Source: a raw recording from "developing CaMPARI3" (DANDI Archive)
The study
CaMPARI is a fluorescent calcium sensor that violet light converts permanently from green to red while calcium is high. Its fluorescence also dims reversibly on binding calcium, the opposite sign to GCaMP. CaMPARI1 and candidate variants were expressed in mice with viral vectors and compared by two-photon imaging of living visual cortex.

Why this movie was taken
It is one of many recordings collected to compare the sensors. Here CaMPARI1 was delivered by local AAV injection (mouse P60, sex not known); primary visual cortex, 180 µm deep by the recording's name, 950 nm excitation. Left: fluorescence, where a calcium rise looks darker. Right: same area, fall below each pixel's 85th percentile in noise units (1 black, 20 white), where dimming looks white. 150 frames, about 0.27 s apart, 0 to 39.73 s; each averages 8 raw frames (30 Hz), smoothed in time (0.40 s) and space. Central 492x492 of 512x512 px; scale not recorded. The excerpt was placed around the clearest local dip in the authors' traces, so is not random. Motion and bleaching are uncorrected; movement, stray light, vessel shadows and noise mottle can also show. Whether stimuli were shown, or photoconversion preceded this file, is not stated.

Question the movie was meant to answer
Does CaMPARI1 fluorescence change over time in this field, and if so where, when, and is it local or field-wide?

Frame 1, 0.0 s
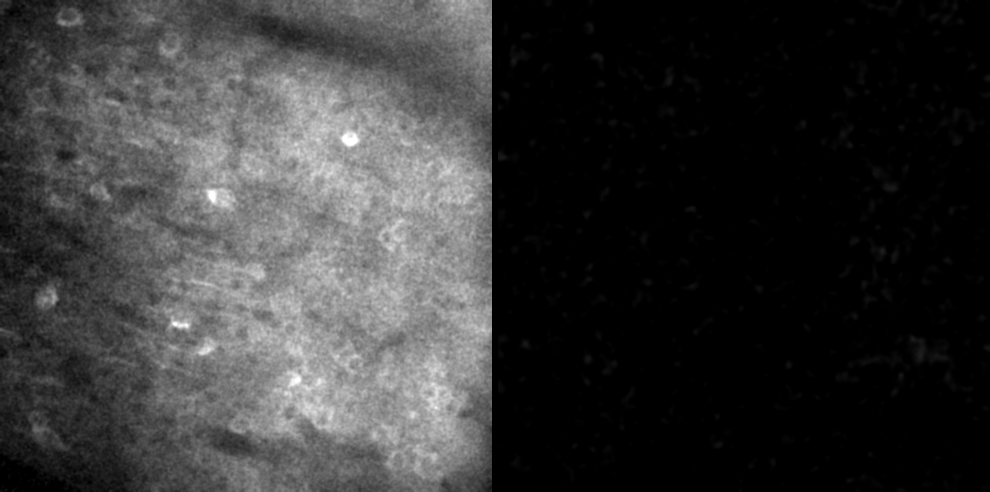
The tissue is superficial visual cortex, probably upper layer 2/3 at this depth, where AAV-infected neurons make CaMPARI1 within a dense felt of axons and dendrites. Several somata appear as rings because the sensor fills the cytoplasm and is sparse in the nucleus, with a group of them toward the lower, brighter side of the field. A few compact, evenly bright bodies could be heavily expressing or unhealthy cells, or autofluorescent material. Thin streaks are probably neurites, the haze between cells is mostly labelled neuropil, and the broad dark bands are probably blood vessels or their shadows.

When a neuron fires, calcium enters through voltage-gated channels and binds the sensor's calmodulin, which dims the fluorophore until pumps and buffers clear the calcium. The recording tests whether such dimming occurs in single cells, in neuropil or across the field.

At the start, nearly all the tissue sits close to its own bright reference level, so the dimming map is almost empty and no soma shows a convincing calcium rise. A faint patch in the neuropil near the ring-cell group is too weak to separate from noise or slight movement. Low calcium fits this state, although bleaching later in the recording would also make the first frames look relatively bright.

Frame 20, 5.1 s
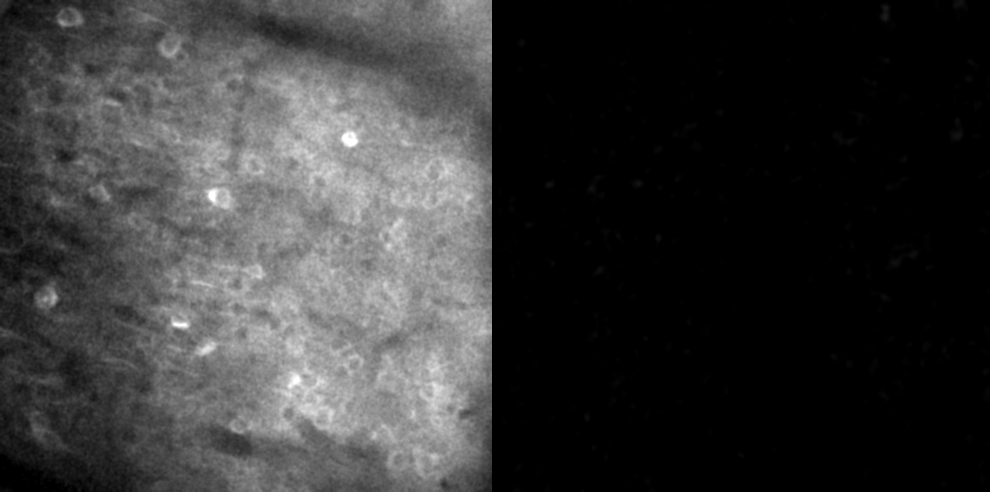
The neurons and neuropil stay near their low-calcium baseline, with no soma or patch of neuropil showing a sustained CaMPARI1 dimming. Weak, scattered dimming spreads over the upper part of the field at about 2.7 to 3.5 s and is gone by 4.3 s. It outlines no cell or process, and the whole field loses only 1 to 2% of its brightness, so it does not count as a calcium event in any one cell. The faint patch near the lower ring-cell group also fades by 5.1 s, which keeps a slight movement or noise origin likely.

The field then reaches its brightest state, and more somata show clear cytoplasmic rings around dark nuclei, including some beside the lower group and in the brighter tissue above it. The tissue has not moved sideways, so lower noise than in the first frame probably accounts for most of this, perhaps with a slightly lower resting calcium; new expression would take hours to days.

Layer 2/3 neurons are known to fire sparsely, and isolated spikes may dim this sensor too little to detect, so the quiet map does not prove silence.

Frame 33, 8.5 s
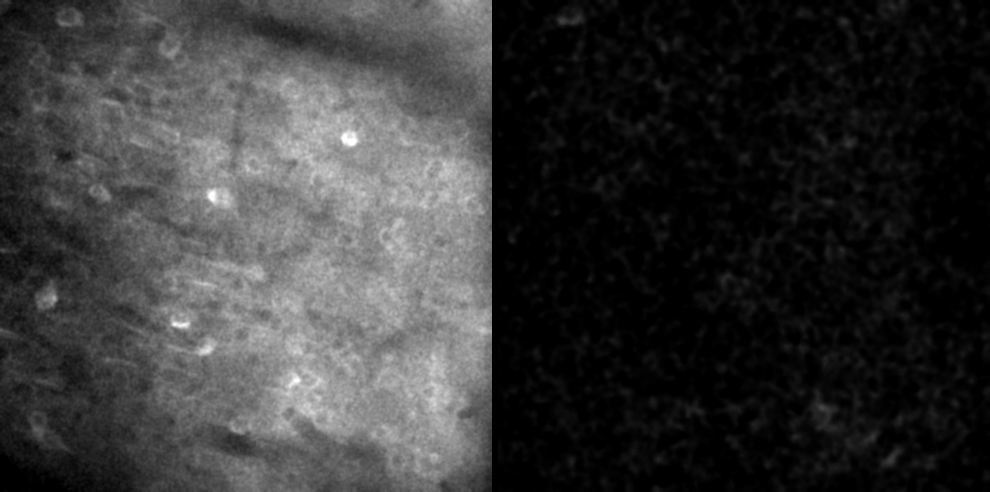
The labelled tissue begins to dim broadly after staying near baseline until about 6.9 s, probably because many axons and dendrites are taking up calcium together. Weak CaMPARI1 dimming appears in upper neuropil at 7.5 s and covers most of the field by 8.5 s, when the field has lost nearly 4% of its brightness. It is stronger over one soma beside the lower ring cells and faintly outlines one near the upper edge.

A timed visual stimulus is a likely drive, although none is documented for this file. In recordings of this sensor from this and other mice, the same broad dimming usually begins near this point of a 12 s cycle counted from the start of recording. In other work, gratings shown for 4 s between grey periods drove CaMPARI1 in mouse V1 (PMC9871923), and layer 2/3 neuropil is known to respond reliably to gratings (PMC5519560).

The somata's rings become paler, as a sensor losing brightness would make them, while the tissue stays in register and the compact bright bodies keep their shape. A small depth shift cannot be excluded, but nothing here requires one. No single-cell calcium event is convincing yet.

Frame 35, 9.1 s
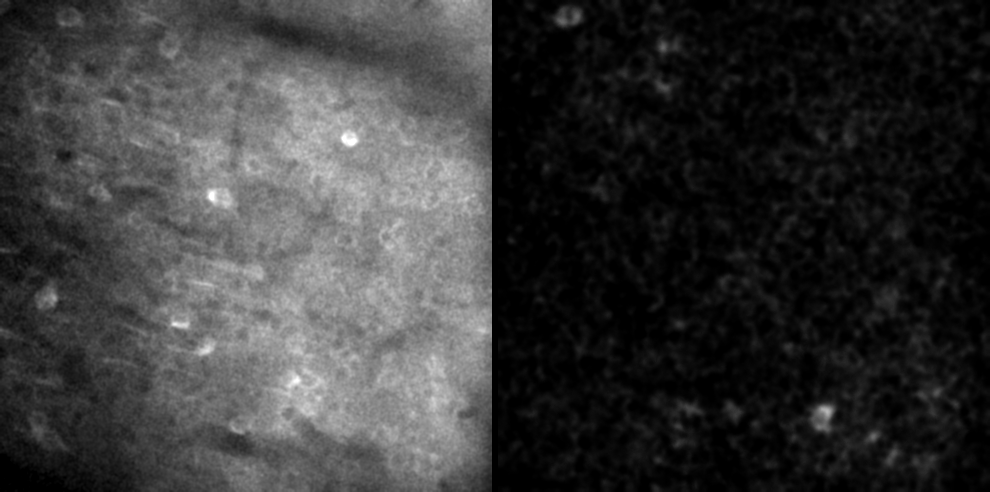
Individual neurons now stand out from the weak, widespread dimming, giving the first good candidates for single-cell calcium rises. Just beside the lower ring-cell group, a soma-sized patch of CaMPARI1 dimming, barely visible at 8.5 s, strengthens through 8.8 s and is strongest at 9.1 s. The soma near the upper edge deepens over the same time and appears as a nearly complete ring, as expected if calcium rises in sensor-filled cytoplasm. A weaker spot appears near another upper soma.

The gradual build-up probably reflects calcium entering during several spikes faster than pumps and buffers remove it, although temporal smoothing hides the true onset. Because the cells dim together within a dimming field, they probably share input, as neurons driven by one stimulus would.

Most compact bright bodies, which should reveal sideways movement most strongly, show little dimming, and the tissue stays within a fraction of a pixel of its earlier position. Defocus of particular somata remains possible; recovery without a change in their shape would favour calcium.

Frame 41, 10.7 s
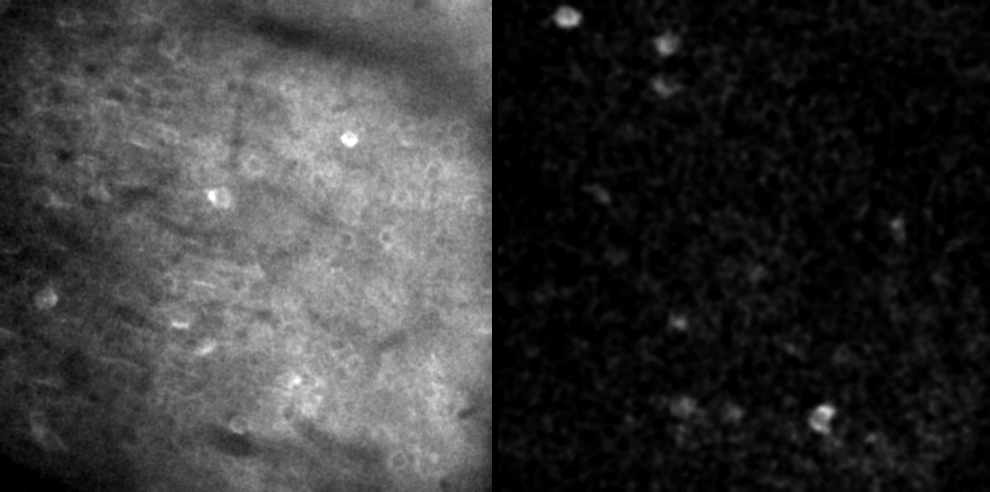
Several somata hold strong dimming within a field that is still broadly dimmed, so calcium is probably raised in these cells above a shared rise in the neuropil. The soma beside the lower ring group peaks around 9.6 to 10.1 s, having lost nearly a fifth of its fluorescence, and is only slightly weaker at 10.7 s. The top-edge soma keeps deepening, and two somata below it join in. The field-wide dimming dips only slightly, from about 5% at 9.6 s to 4.6% at 10.7 s, so the shared component persists.

The dimmed cells lose their rings in the fluorescence because their bright cytoplasm fades toward the brightness of the surrounding neuropil. A bright streak, probably the rim of another soma, also dims in place. Defocus could pale particular cells too, but it should bring others into focus, and no cell brightens in a comparable way. A touching bright pair nearby stays unchanged and the tissue stays in register. Weaker soma-sized patches elsewhere may be further neurons that respond less.

Calcium sustained by repeated spikes is therefore the better explanation, although without recovery it is unproven.

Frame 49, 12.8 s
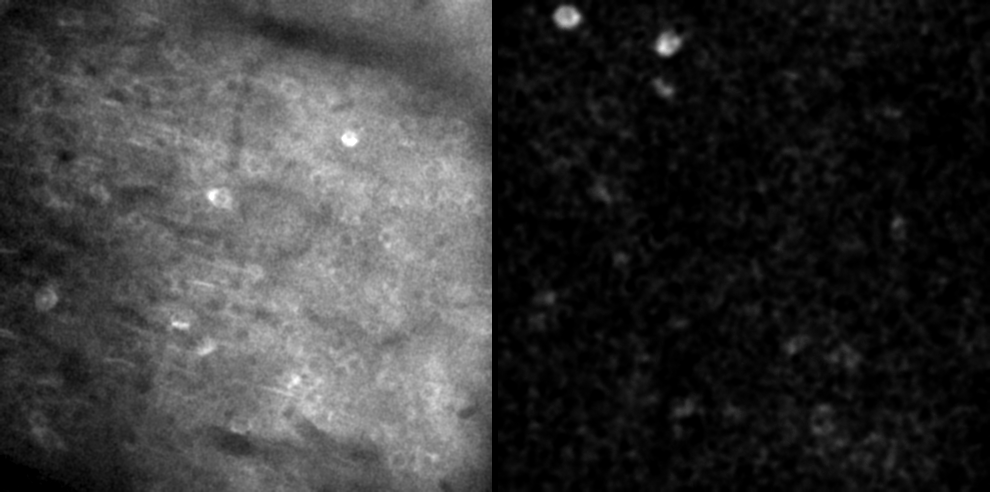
The soma beside the lower ring-cell group returns nearly to baseline while two near the top stay dimmed, so the cells no longer share a time course. Its CaMPARI1 dimming weakens slowly until about 12.0 s, then falls to a faint ring by 12.8 s, ending an episode of roughly 4 s. Spiking probably stopped there and pumps and buffers cleared the ion.

The top-edge soma reaches its deepest dimming at about 12.0 s, having lost more than a quarter of its fluorescence, and the next one below follows at 12.5 s. Both are consistent with calcium still high in their cytoplasm. The field-wide dimming rises again to about 5% at 11.7 to 12.3 s and then starts to ease.

The broad dimming has lasted about 4 s, the length of the gratings used with this sensor in other work (PMC9871923), so a stimulus may have just ended; no stimulus record confirms it. The bright streak recovers over the same seconds without shifting, which fits a second cell returning to low calcium. Recovery in place, with the tissue in register, favours calcium over movement. Two faint patches above the recovering soma are too weak to interpret.

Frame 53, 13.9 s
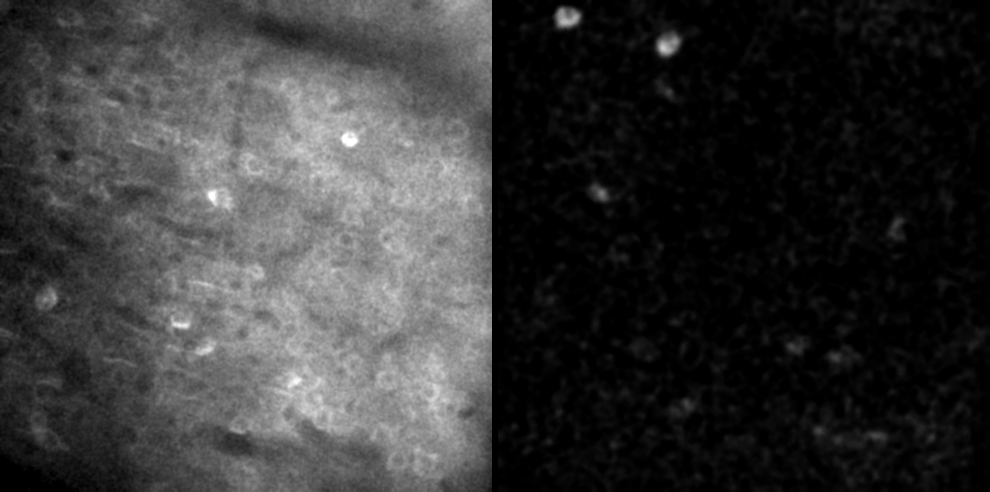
Two upper somata keep their CaMPARI1 dimmed while most other signals fade, which strengthens the case for prolonged calcium elevation in these cells. The field-wide dimming eases from about 4.6% at 12.8 s to 3.4% at 13.9 s, while the top-edge soma weakens only slightly and the one below it stays strong. Late spikes could sustain this, but slow release of calcium by the sensor could as well, since CaMPARI1 is known to have slow kinetics (PMC6202339).

The third upper soma, just below them, recovers gradually, so neighbours again differ in timing. A separate soma-sized patch further down the dimmer side, weakly dimmed since about 10 s, strengthens and becomes more compact by 13.9 s. It is probably another neuron whose calcium peaks later, although it is weak and needs to recover independently. A faint streak along the lower vessel edge follows no cell body and fits slight movement or a change at the vessel wall better than firing.

The tissue stays in register through these changes, so a common displacement does not explain why cells side by side recover at different rates.

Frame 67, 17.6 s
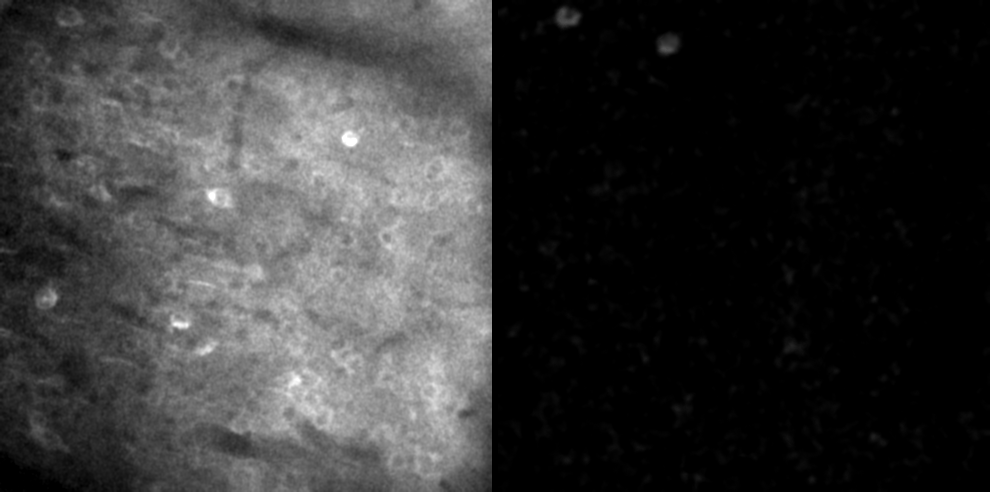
The two upper somata that stayed dim now recover, probably because sustained spiking has ended and pumps are lowering their calcium. Both hold strong CaMPARI1 dimming through 15.7 s. The lower one then drops sharply by 17.1 s while the top-edge cell declines more gradually, and both remain weak rings at 17.6 s. Each cell reappears in the fluorescence as a cytoplasmic ring in its old position. After roughly 8 to 9 s of dimming in the top-edge cell, slow calcium release by the sensor probably lengthens the tail.

The dimmer-side patch fades strongly between 16.0 and 16.8 s, giving the independent recovery I wanted, though it was weak. A soma-sized patch above the lower ring group instead strengthens until about 16 s and then fades only partly, so cells again differ in timing.

The background mottle also quiets across the field by 17.1 s, leaving the field about 1% below its earlier brightness. Neuropil calcium has therefore probably returned close to rest. The rings stand out more clearly because the sensor in them is bright again; the tissue itself has not visibly moved.

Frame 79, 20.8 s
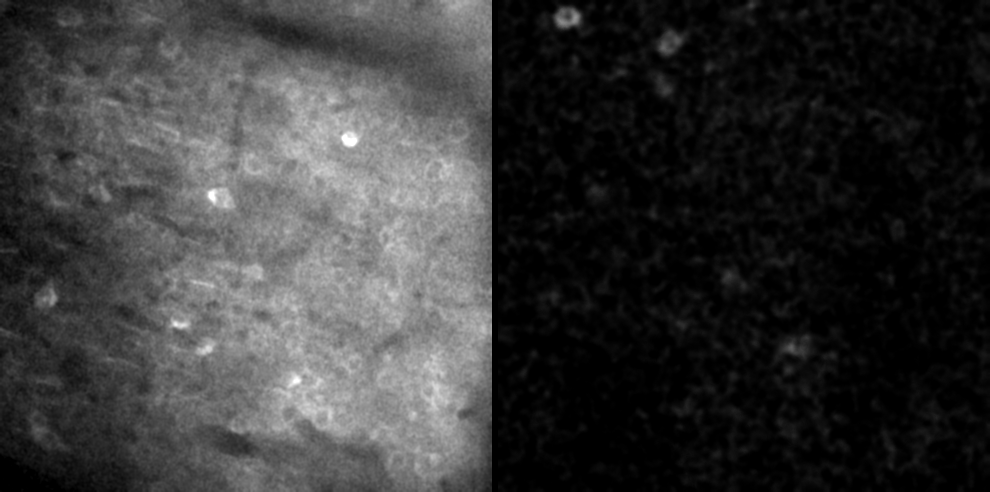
The two upper somata finish most of their recovery and then dim again together, so the same neurons are probably being recruited a second time. Their CaMPARI1 dimming falls to faint rings by 19.7 s, as expected if calcium is being cleared, although the top-edge cell is still roughly a tenth below its level before the first bout. It then rebuilds at 20.3 to 20.8 s, most strongly in the top-edge cell, while the third upper soma reappears weakly. A patch just above the lower ring-cell group begins strengthening earlier, from about 19.2 s, and a fainter patch near the centre appears by 20.8 s.

Weak dimming also spreads across most of the field over the last second, much as it did around 8.5 s. The two onsets are about 12 s apart. In other recordings of this sensor the field dims on the same 12 s cycle, so renewed input from a timed visual stimulus is the likeliest cause, raising calcium in both neuropil and these cells. The bright streak starts to fade again without shifting, as the rim of a responding cell would. A depth shift that recurs on the same cycle in several animals is less likely.

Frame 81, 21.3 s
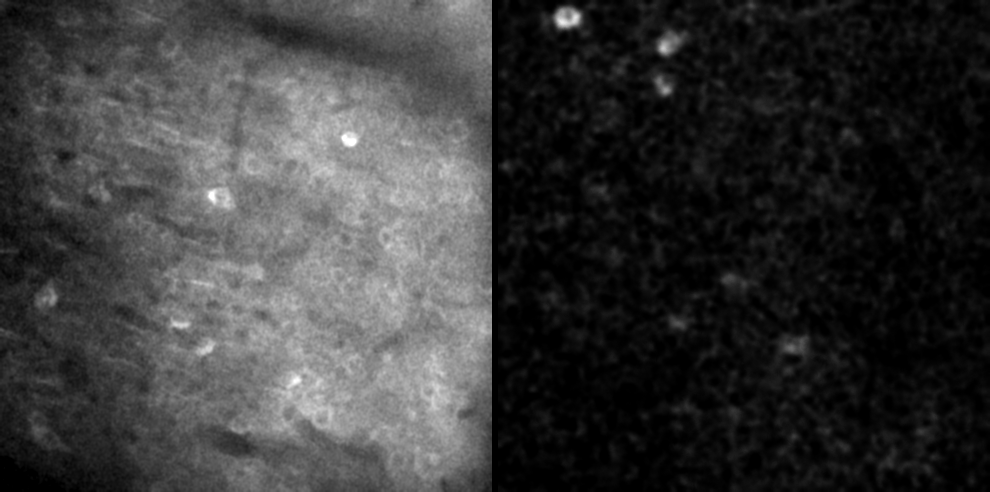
The three upper somata dim further together, repeating the grouping seen at about 10.7 s, as expected if a second bout of shared input is driving the same neurons. The top-edge cell remains the strongest, while the third soma changes most, going from a faint smudge at 20.8 s to a distinct patch by 21.3 s. Repeated spikes could load calcium this way, and the top-edge cell's dimming still follows its cytoplasm around a nucleus.

The bright streak develops its own weak dimming patch while keeping its position, so it is probably the rim of another responding soma. The touching bright pair beside the middle of the field stays the same, and no other cell brightens as these fade. Both observations argue against the focal plane moving.

The patch above the lower ring group strengthens only slightly and the central one hardly changes, so the strong response is confined to a few cells. The soma beside the lower ring group, which dimmed strongly in the first bout, does not stand out from its surroundings. A cell that answers one bout and not the next could be selective for what the animal was shown. The background dimming deepens across the field to about 5%.

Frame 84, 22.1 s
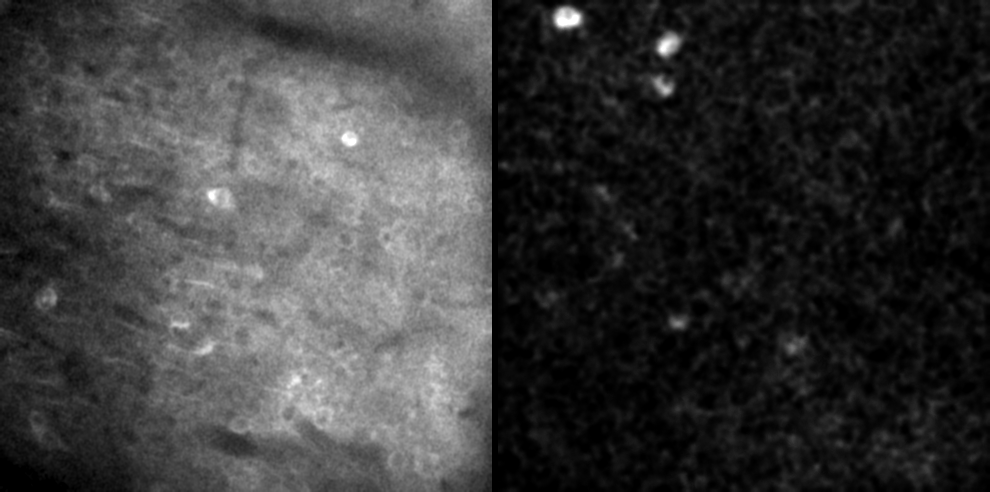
The three upper somata keep dimming as the field-wide dimming reaches its deepest so far, about 6%, so local and shared calcium rises are peaking together. The second soma strengthens most clearly, the third only slightly, and the top-edge cell's ring partly closes over its nucleus. Continued spiking that brings calcium in faster than pumps remove it could produce this slow climb. The closing ring is not evidence of nuclear calcium, because spatial smoothing, display saturation or cytoplasm above and below the nucleus could also fill it.

The patch above the lower ring-cell group weakens slightly and the central one becomes diffuse, while the dimming on the bright streak strengthens slightly. That divergence argues against one uniform loss of brightness, such as stray light or a change in laser power, and fits cells with different activity. The fall is also roughly proportional to local brightness, as dimming of the sensor itself would be. The compact bright bodies keep their form, so displacement is a weaker explanation than shared firing. New faint spots in the dimmer tissue are too weak to interpret.

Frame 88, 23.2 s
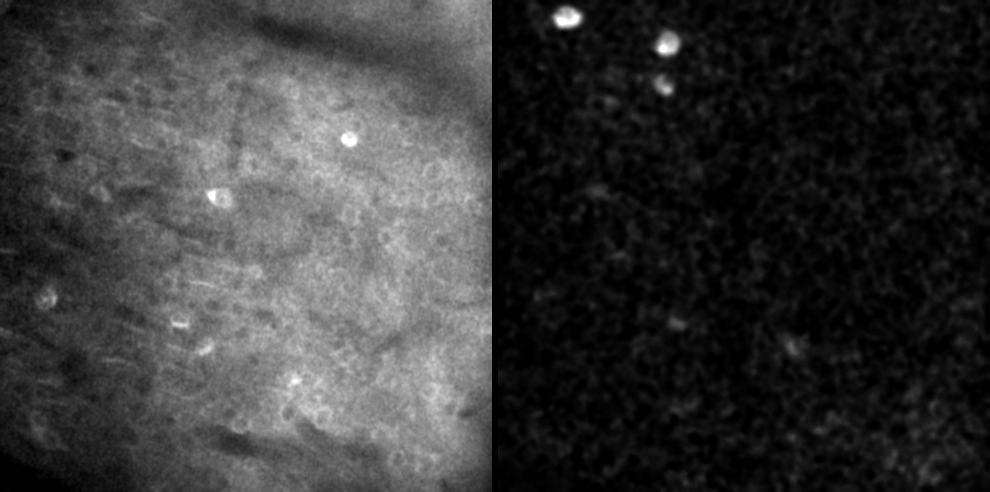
The same three upper somata hold their dimming as the shared neuropil component just begins to ease, so calcium in these cells stays well above that of their surroundings. The second soma changes most: its CaMPARI1 dimming grows from a partial, slanted ring into a rounder patch covering most of the cell by 23.2 s. Continued spiking could be loading its cytoplasm with calcium, with slow clearance or sensor release holding the top-edge cell near its maximum. The third soma becomes more compact but hardly stronger, so its calcium load has probably levelled off.

The bright streak starts to lose its dimming from about 22.9 s, and the background mottle weakens in the upper, brighter tissue, although the field is still about 5% below its resting brightness. The upper somata do not yet recover. That separation favours calcium in particular cells over one shared loss of brightness. The compact bodies keep their shape and place, so the frames give no sign that a moving focal plane is producing it.

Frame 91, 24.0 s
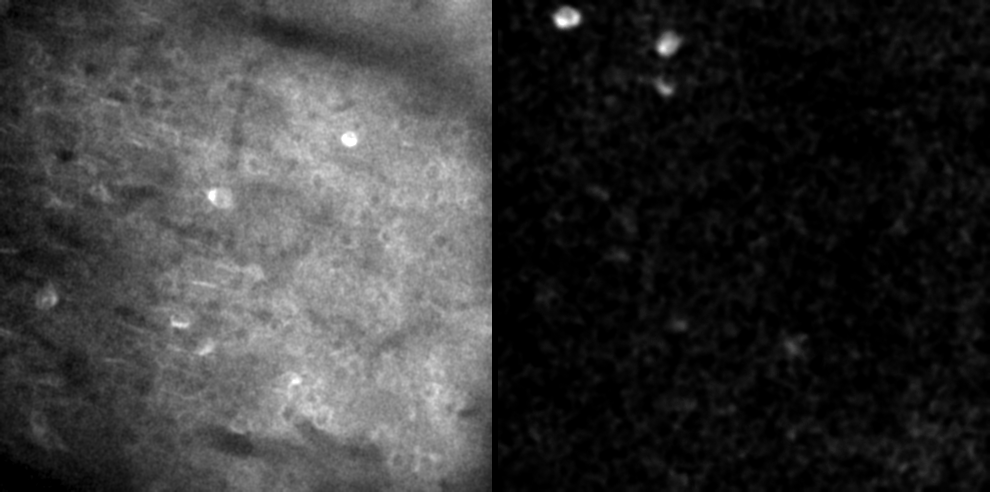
The third upper soma begins to recover while the other two stay strongly dimmed, probably because its spiking has slowed and pumps are lowering its calcium first. Its CaMPARI1 dimming shrinks over about 0.8 s from a compact patch to a thin crescent along one side of the cell. The second soma loses a little of its rounded filling and becomes slanted again, and the top-edge cell hardly changes. Calcium still high in those two, or slow release by the sensor, could explain the lag.

The uneven retreat within the third soma is a caution: cytoplasmic calcium should even out quickly across a cell body. The crescent probably marks where labelled cytoplasm is thickest in this section, so that the weak signal survives longest there, though a small local shift is not excluded.

The bright streak's dimming has roughly halved from its peak and the background quiets further, about 4% below resting brightness, as calcium falls across the neuropil. The patch above the lower group fades only slightly.

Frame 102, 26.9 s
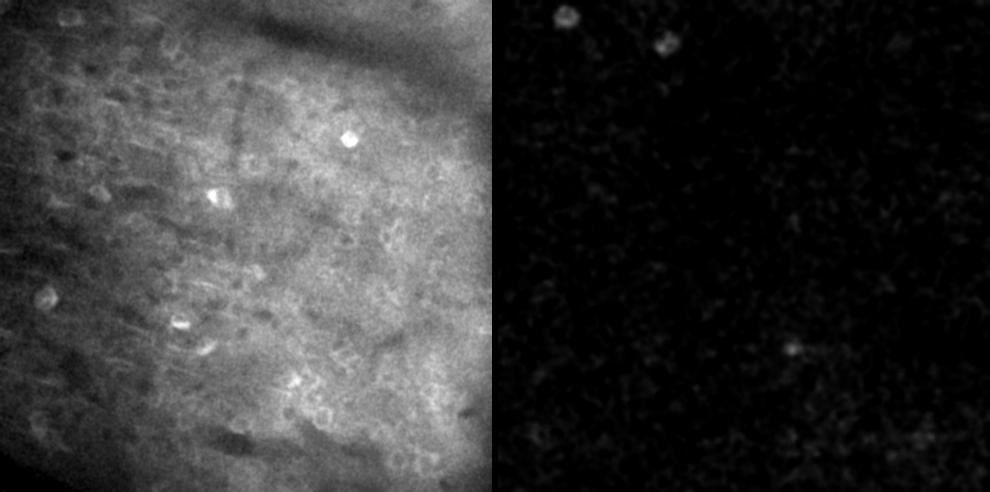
The upper somata recover in sequence, as expected if their spiking has slowed and pumps are now lowering calcium in each. The third soma's CaMPARI1 dimming shrinks to a thin sliver by 25.6 s and is almost gone at 26.9 s. The top-edge and second cells weaken slowly until about 25.9 s, then faster, leaving faint rings after a bout of roughly 6 s. The rings follow their cytoplasm, and the fluorescence again shows sensor-filled rings around dark nuclei.

The field-wide dimming eased to about half its peak by 24.5 s, before the top-edge and second cells, so neuropil again recovers first, as it did in the first bout. The cells return in place while the surrounding anatomy stays the same, which fits clearance of calcium better than tissue coming back into focus.

The patch above the lower ring group behaves differently, becoming compact from 25.9 s and persisting. It is a weak candidate for a separate local calcium rise, and its independence also argues against one shared displacement.

